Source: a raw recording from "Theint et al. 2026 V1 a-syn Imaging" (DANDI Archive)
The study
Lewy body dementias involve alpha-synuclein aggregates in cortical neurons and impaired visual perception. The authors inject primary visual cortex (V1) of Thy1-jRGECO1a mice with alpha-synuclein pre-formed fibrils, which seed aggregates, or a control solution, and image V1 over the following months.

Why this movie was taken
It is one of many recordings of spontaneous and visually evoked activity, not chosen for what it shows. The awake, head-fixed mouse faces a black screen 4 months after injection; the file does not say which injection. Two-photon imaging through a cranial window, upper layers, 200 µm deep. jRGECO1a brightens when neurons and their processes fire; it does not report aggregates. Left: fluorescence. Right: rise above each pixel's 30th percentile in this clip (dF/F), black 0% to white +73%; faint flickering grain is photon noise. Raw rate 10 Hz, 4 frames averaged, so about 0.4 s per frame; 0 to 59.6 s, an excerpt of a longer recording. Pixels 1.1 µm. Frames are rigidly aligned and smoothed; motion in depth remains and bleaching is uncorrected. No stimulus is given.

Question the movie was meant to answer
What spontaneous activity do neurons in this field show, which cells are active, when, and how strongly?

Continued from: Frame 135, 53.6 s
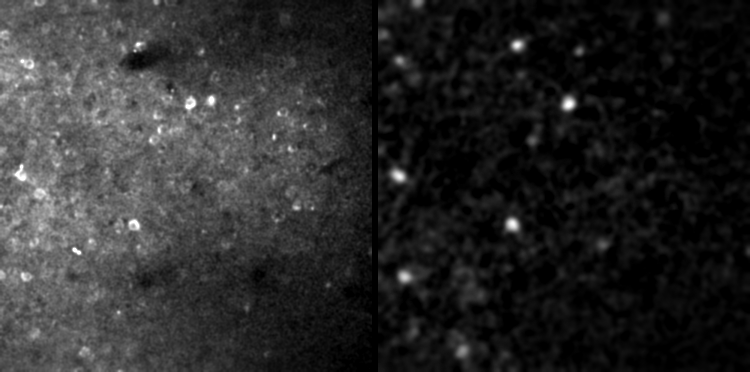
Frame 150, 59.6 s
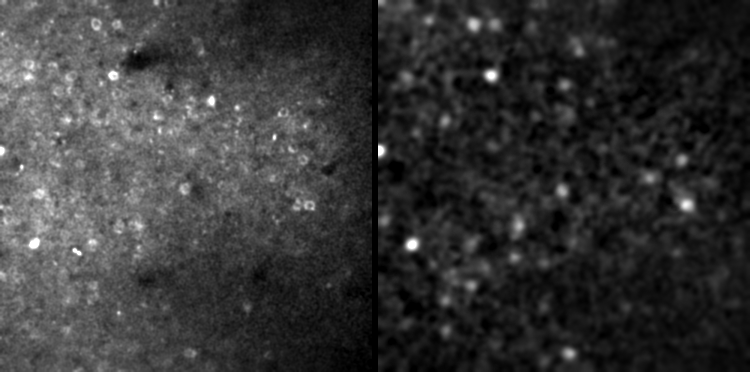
The network quietens, with a few neurons taking turns, pauses almost completely, then ends in a broad, moderate rise. By 54.4 s the five leaders of 53.6 s are at 30% or less, as expected 0.8 s on. The recurrent upper-left soma bursts at 54.8 s, a right-side soma peaks at 55.6 s and a lower-central one at 57.6 s, probably on bursts.

Some cells return. The left-border soma of 53.6 s fires strongly at 56.4 s and is still raised at 56.8 s. The central neuron of the first frame is raised at 54.4 s, at 58.0–58.4 s and at 59.6 s, so it fired in separate episodes.

At 58.4 s several neighbouring lower-left somata rise together, suggesting shared local input, and are faint by 58.8 s, when no neuron stands out anywhere and neuropil dips. At 59.2 s an upper-right soma leads.

By 59.6 s neuropil has brightened across nearly the whole field and about a dozen somata are strongly raised, four of them near or at the top of the scale. Bleaching would lower late values, so it cannot explain this rise. Shared, perhaps arousal-related, input could. This frame matches the usual tissue pattern least well and two small fixed bright spots dim in it, so a slight depth shift may add to the weaker signals.

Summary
Layer 2/3 excitatory neurons in V1 fire when recurrent, thalamic and arousal-related inputs push them past threshold. Spikes admit calcium, jRGECO1a brightens, and clearance dims it again, halving in 0.11 to 0.18 s in other Thy1-jRGECO1a mice (PMC6181368). With only a black screen ahead, this network fired sparsely: typically about two somata at a time above half the display range, none in roughly one frame in six, and up to nine before the last frame's thirteen. About 70% of such events lasted a single 0.4 s frame. Longer ones probably reflect repeated spiking, as in one cell from 18.0 to 20.4 s.

Activity was unevenly shared. One upper-left soma burst again and again (4.4–11.2, 20.8–23.2, 25.6–26.0, 30.0–34.4, 48.0–49.6 and 54.8 s) with silences of up to 9 s, and it and two central cells made up about a fifth of all strong activity.

Near-silence (13.2, 15.6, 29.6, 44.0–44.4, 58.8 s) alternated with broader rises in neuropil and somata (20.0–20.8, 28.8, 44.8, 52.8, 59.6 s). Shared input, perhaps arousal-related, fits these rises. The resting tissue pattern stayed steady, so depth motion explains little of this, except perhaps part of the last frame. There was no consistent direction of spread.

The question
Largely answered for this field. Spontaneous activity is sparse, rotating and only weakly synchronised. Strong events reach at least the display's 73% limit, so their true peaks are unknown. A few cells recur through the minute: the upper-left soma most, then the central soma that leads at 0.0 s and is active again at 10.8, 14.0, 20.8, 25.2, 28.4, 58.0 and 59.6 s. The lower right looks quiet, but it is shadowed and its dim signal is damped, so firing there cannot be judged. Single-frame gains and losses fit this fast indicator, and many are probably real bursts. Spike counts and any effect of alpha-synuclein cannot be read here: the injection is unstated. Three other recordings of the dataset are also sparse, but their treatments and fields are unmatched. In another fibril model, somatosensory neurons became more active (PMC8643497), which this movie can neither support nor refute.

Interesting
1. Neuropil and strong somata rise together only loosely (correlation about 0.5 after subtracting local neuropil). Neuropil peaks with few strong cells at 20.8 and 35.6 s, somata join 0.4 s after the 20.8 s peak, and five somata fire as neuropil falls at 53.6 s. This could separate broad subthreshold input from cell-specific drive. In V1, neuropil fluctuations are known to be coherent across the cortical surface (PMC5519560). Some of the glow also appears in the vessel shadow, so it includes light from outside the focal plane. Confidence is moderate; record pupil and running with fast multi-plane imaging.

2. Adjacent neurons can rise together yet follow separate courses. A touching pair near the centre starts equally at 20.0 s, one leads at 20.4 s, and the other fires at 21.2 s while the first is silent. They may share input but differ in excitability or inhibition. Across the field, pairwise correlation beyond neuropil is small and barely depends on distance. Confidence is moderate; test with longer recordings and paired patch recordings or single-cell stimulation.

3. A compact lower-left pair of bright spots and a bright soma near the vessel-like shadow stay bright throughout, yet never rise by more than about 20%. The spots could be lysosomal jRGECO1a, known in V1 neurons and in these Thy1 lines (PMC4846379, PMC6181368), or lipofuscin; the soma could have high expression or chronically raised calcium. Confidence is high for persistence, low for cause. Test with spectral imaging, and LAMP1 and alpha-synuclein staining of the same cells.

